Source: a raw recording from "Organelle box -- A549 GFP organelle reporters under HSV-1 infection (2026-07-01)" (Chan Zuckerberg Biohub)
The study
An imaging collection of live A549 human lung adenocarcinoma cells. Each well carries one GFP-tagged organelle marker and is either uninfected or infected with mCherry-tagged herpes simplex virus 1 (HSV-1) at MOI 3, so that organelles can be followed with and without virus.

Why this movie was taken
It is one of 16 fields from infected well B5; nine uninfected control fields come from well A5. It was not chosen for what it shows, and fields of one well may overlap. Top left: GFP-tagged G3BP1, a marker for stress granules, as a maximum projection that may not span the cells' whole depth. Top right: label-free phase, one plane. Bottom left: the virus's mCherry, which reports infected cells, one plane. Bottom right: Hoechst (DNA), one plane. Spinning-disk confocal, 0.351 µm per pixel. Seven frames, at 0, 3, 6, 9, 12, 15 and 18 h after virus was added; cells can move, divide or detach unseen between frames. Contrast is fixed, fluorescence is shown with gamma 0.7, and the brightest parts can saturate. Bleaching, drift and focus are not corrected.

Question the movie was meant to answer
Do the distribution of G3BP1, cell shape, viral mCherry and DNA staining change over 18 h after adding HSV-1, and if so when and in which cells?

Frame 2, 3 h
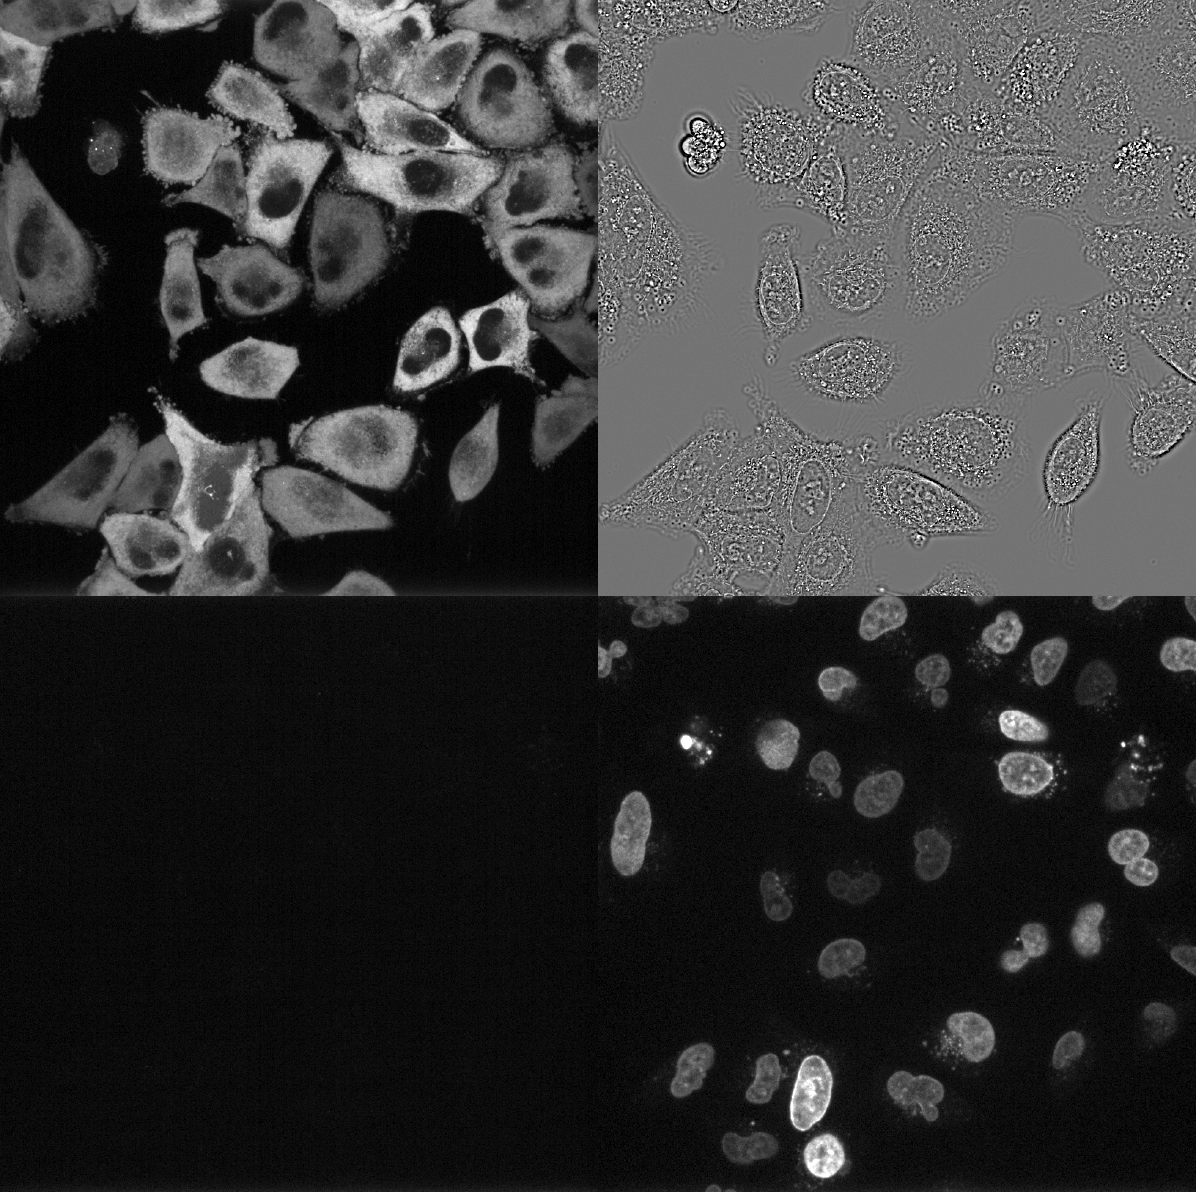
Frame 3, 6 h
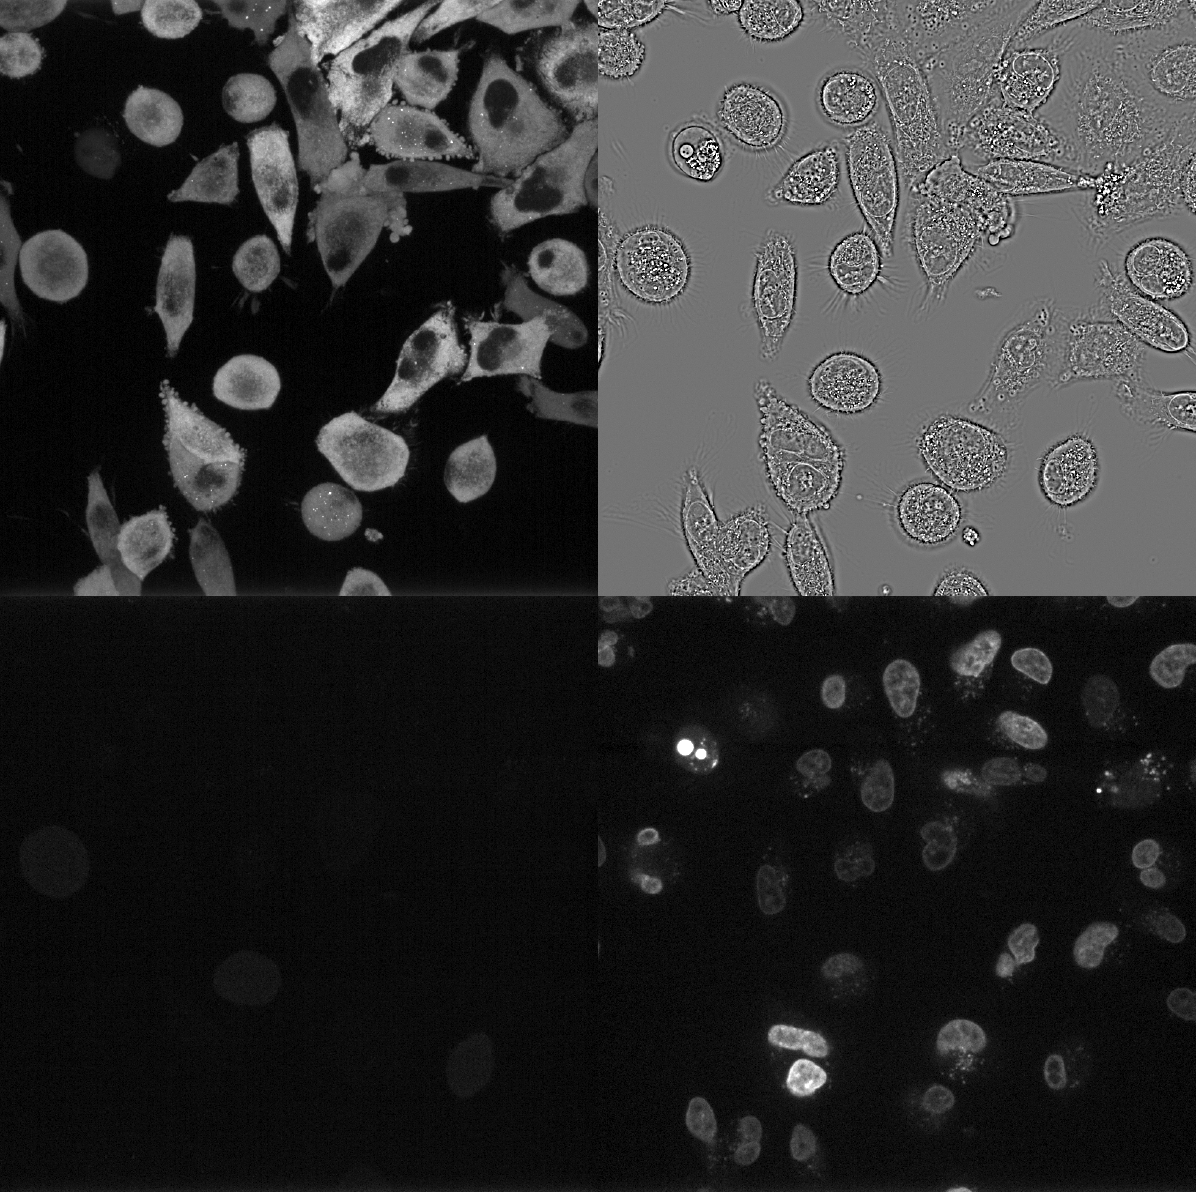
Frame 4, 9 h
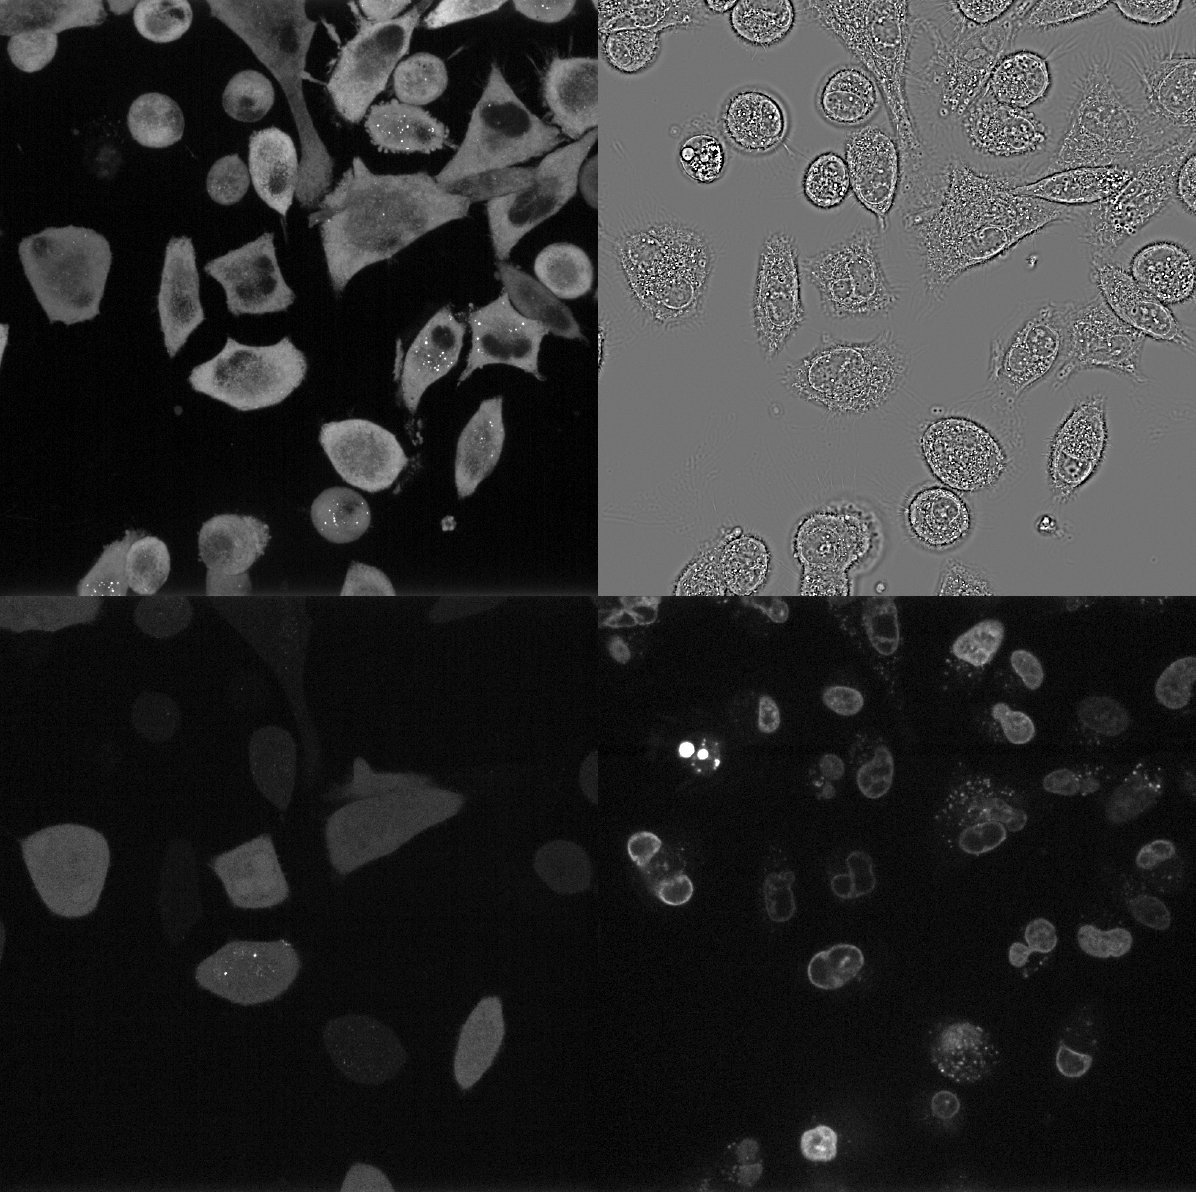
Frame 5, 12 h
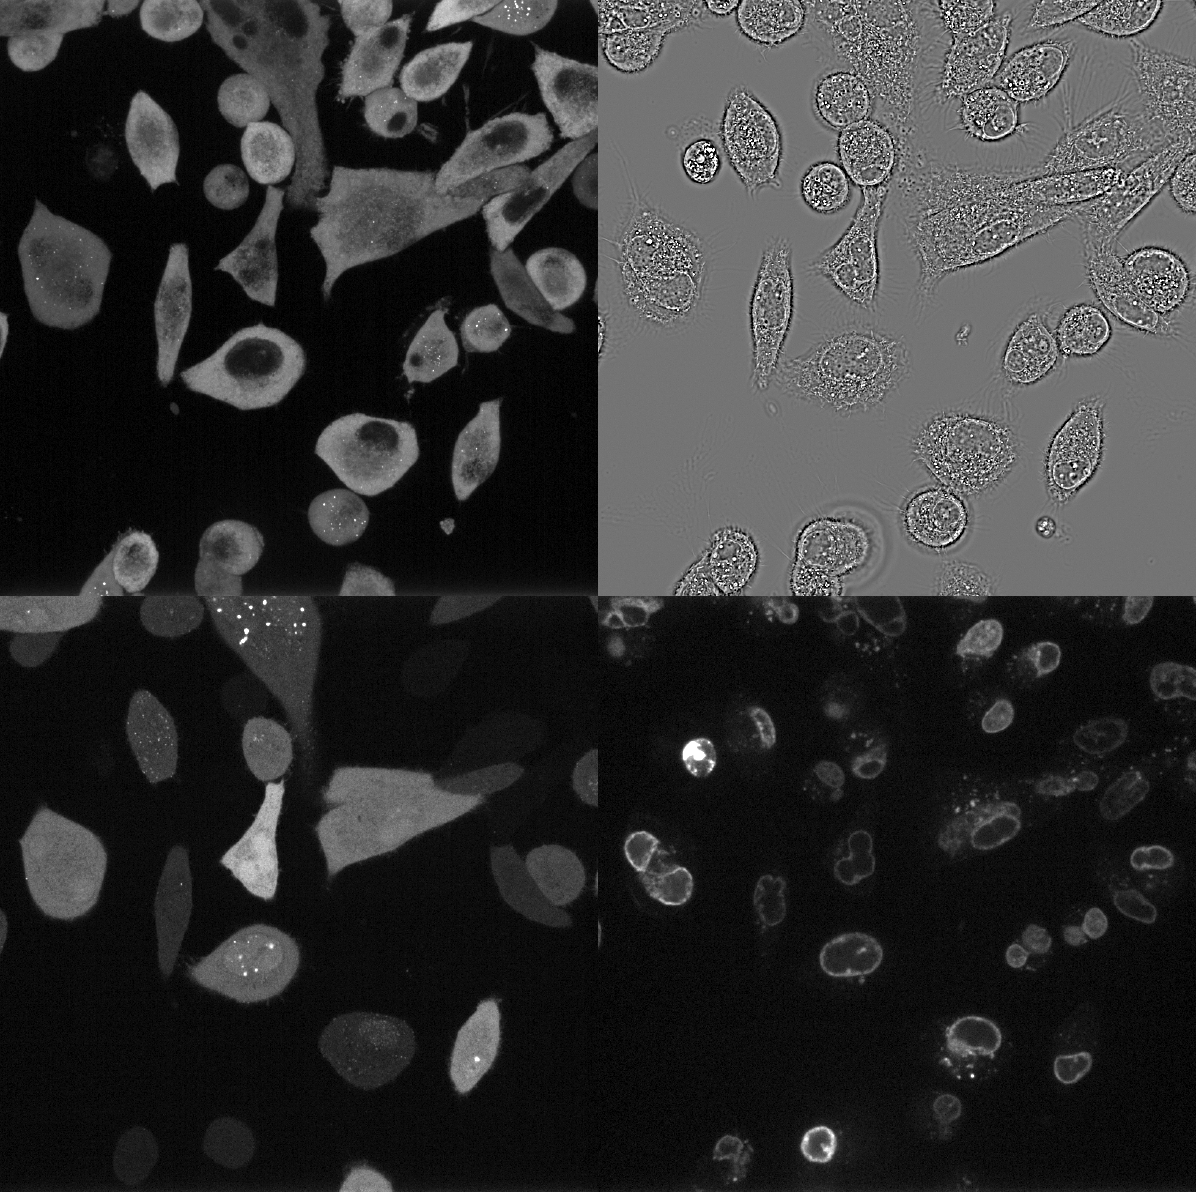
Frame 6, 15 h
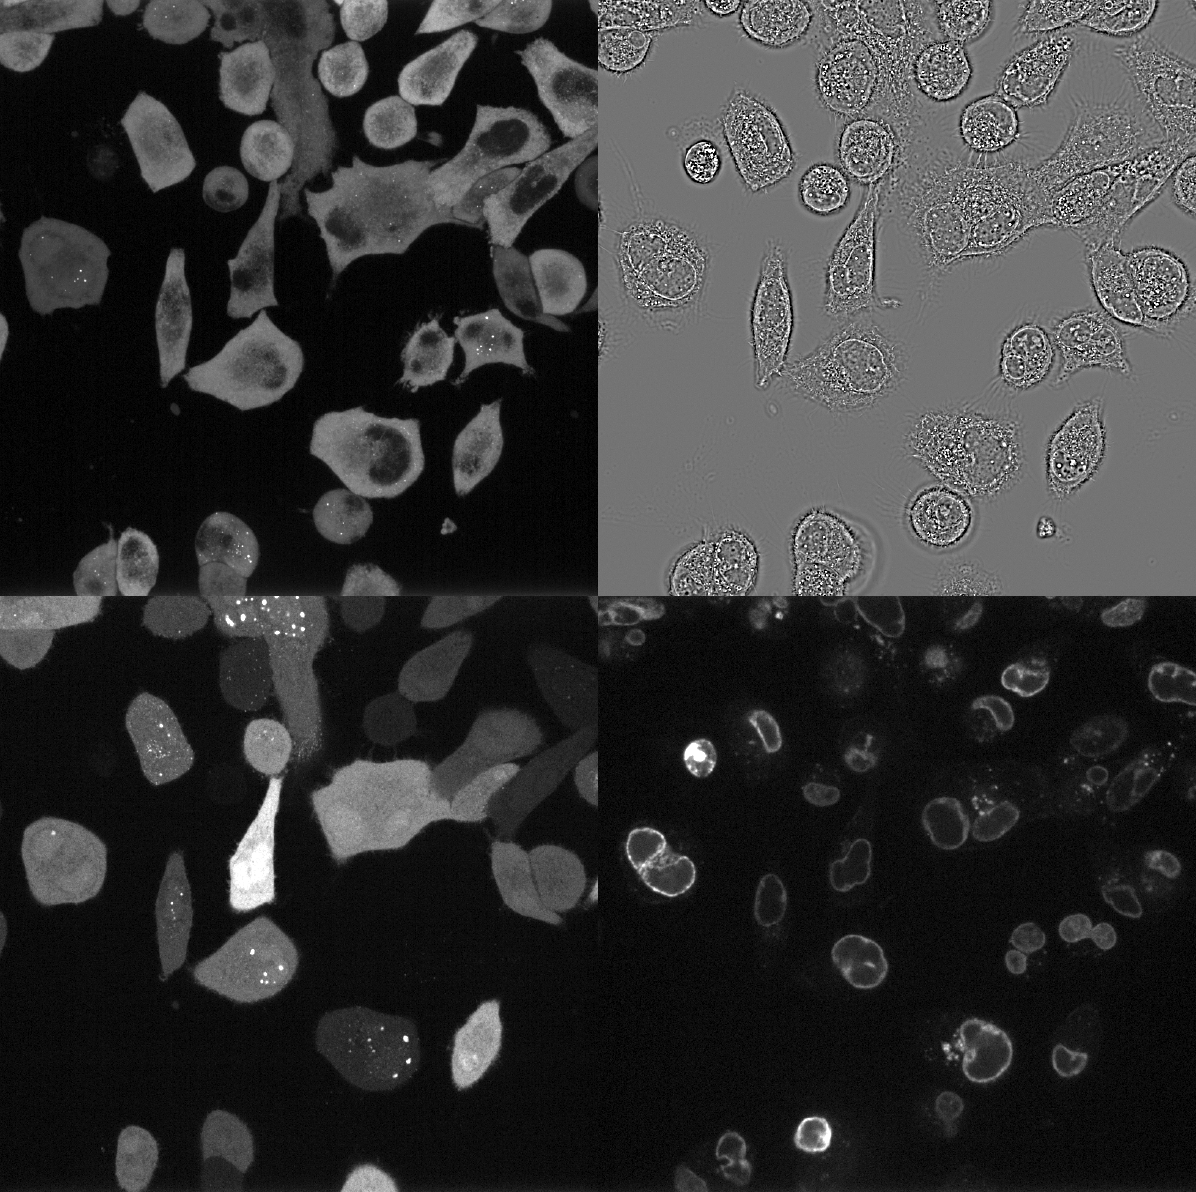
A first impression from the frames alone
Cells contract before the viral reporter is clear, then several re-spread as viral expression rises. Frames: covered area falls from 61% at 0 h to 56% at 3 h, about 40% at 6 h and 36% at 9 h, while only three cells show clear faint mCherry at 6 h. The left, central and small central cells then flatten as mCherry rises. The upper-left cell becomes a spindle by 12 h, and upper-right cells flatten by 18 h. Two uninfected fields kept gaining area. Known: HSV-1 rounding is usually read as progressive cytopathic effect. Inference: there may be an early reversible loss of adhesion, from entry, early gene products or the inoculum, distinct from late collapse. Recovery is asynchronous and follows each cell's reporter, which fits a cell-intrinsic viral clock better than an inoculum factor washing out of the whole well.

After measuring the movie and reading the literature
Herpes-infected cells round up; some flatten again
After herpes simplex virus is added, human lung cells pull in and round up, mostly by 6 hours and before the virus's red reporter is easily seen; 19 of 38 tracked cells later spread out again, all of them cells that had switched the reporter on by the end, though exact timing and cause are not established.

No mock, inactivated or replication-blocked inoculum was filmed, and there is one infected well. Cause therefore cannot be tested here. The one timing test that could be run came out against tight coupling: among re-spreading cells, growth coincided with each cell's own reporter onset no more than after shuffling (p=0.44).

What is seen is still clear. A549 cells given HSV-1 pull in their edges: covered area falls from 63% to 58% at 3 h, 40% at 6 h and 37% at 9 h, while detectable mCherry covers only 1.5% of the field at 6 h. Phase, a single plane independent of GFP projection, shows flat cells turning into round ones with retraction fibres. Nuclear counts hold, so the footprint shrinks and cells are not lost. All four infected fields contract; both uninfected fields gain area. The fields show no detectable overlap.

Then some cells flatten. The left cell grows from 511 to 1044 um2 between 6 and 12 h and the small central cell from 279 to 576 by 9 h. Of 38 tracked cells, 19 regained more than 20%: 6/10, 7/10 and 6/14 in three fields but 0/4 in the fourth. They were 14 of 19 cells whose reporter was on by 9 h, 5 of 14 with later onset, and none of 5 that never lit. Over the same hours, positive cells grew more often: 13/19 against 4/19 at 6-9 h, 22/29 against 1/9 at 9-12 h. This survives adjustment for size and roundness (p=0.0004), although 6-9 h alone is weaker (p=0.055). After 12 h there is no difference, roundness itself does not differ, one very bright cell stays round, and 4 of 19 shrink again.

So the reader's observation holds, and recovery does track which cells express the reporter early. That viral expression times the recovery is not shown: fitter cells might do both, or early-infected cells may simply be further along. Four of five never-positive cells also shrank, so inoculum remains possible for contraction.

The record reports none of this. Vaccinia-infected cells contract before their reporter appears (PMC2794559), and HSV-1 pUL7-pUL51 stabilises focal adhesions against rounding (PMC5215335). What may be new is the partial recovery in HSV-1, in 19 of 38 selected cells of one well. Dense adhesion imaging with the missing controls would decide it.

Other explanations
1. Contraction caused by inoculum or medium change (about 20%). For: begins by 3 h, almost field-wide, and 4 of 5 tracked cells that never crossed the reporter threshold also shrank over 10% from 6 to 18 h. Against: steepest fall is 3-6 h; negative cells keep shrinking to 12 h. What well A5 received is not stated.
2. Fitter or faster cells both express earlier and recover better, without expression causing recovery (about 35%). For: onset time predicts which cells recover, but not when among those that do (p=0.44). Not excluded.
3. Early-infected cells simply contracted earlier, so only their recovery fits in the window (about 25%, compatible with the main reading). Later sampling would separate this.
4. Regression to the mean (about 10%). Against: adjusted p=0.0004.
5. Single-plane mCherry detection bias (about 5-10%). The threshold shifts the apparent onset; start-of-interval reporter still predicts growth (p=0.0007).
6. Overlap, segmentation error or fusion counted as spreading (under 10% for isolated cells; possible in the upper-right group). Isolated cells in phase show real flattening.
7. Bleaching, threshold, focus (under 3%): phase agrees; uninfected GFP does not fall.
8. Mitotic rounding (under 3%): inferred from too many cells rounding at once; nuclei inspected in a check show no wave of mitotic figures.

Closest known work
Nearest: PMC2794559 (opened): vaccinia-infected cells contract 2-3 h before a viral YFP reporter is detected, dependent on F11 and RhoA. Same: contraction before the reporter, live. Different: a poxvirus; recovery of area is not described in passages read.
PMC5215335 (opened): HSV-1 pUL7-pUL51 sits at and stabilises focal adhesions; mutants round faster. Same: HSV-1, adhesion, a viral factor opposing rounding. Different: fixed cells; no contraction followed by recovery in passages read.
PMC5686157 (opened): mouse cytomegalovirus rounding from 6 h with retraction fibres, M25-dependent; no recovery in passages read.
PMC8500954 (opened): HSV-1 raises active RhoA and stress fibres in trabecular meshwork cells; no shape time course in passages read.
PMC9262197 (opened): HSV-1 organelle remodelling; no area recovery in passages read.
Left as new: partial area recovery of reporter-positive HSV-1-infected A549 cells after early contraction, 19/38 cells in one well.

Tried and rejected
Rejected as whole causes: GFP dimming (three thresholds, phase), cell loss (nuclear counts), drift (under 9 px per step in all movies), regression to the mean (adjustment and permutation), a single field driving the result (leave-one-out), overlapping fields.
Projection and excerpting: GFP is a maximum projection and could hide thin edges or merge stacked cells, but single-plane phase shows the same contraction and flattening. mCherry is one plane with black point and gamma, so faint early reporter may be missed; onset is detection, not start of expression. Seven frames at 3 h blur order within an interval.
Claim withdrawn: that recovery is timed by each cell's own onset (p=0.44).
Not done: automatic tracking before 6 h (cells touch; checked by eye), cell-by-cell measurement of the upper-right group, manual correction of all 38 tracks. Tracks exclude edge cells, merges and jumps over 1.9-fold, so 38 is a selected set. Older HSV and cytomegalovirus literature was not covered by the search.

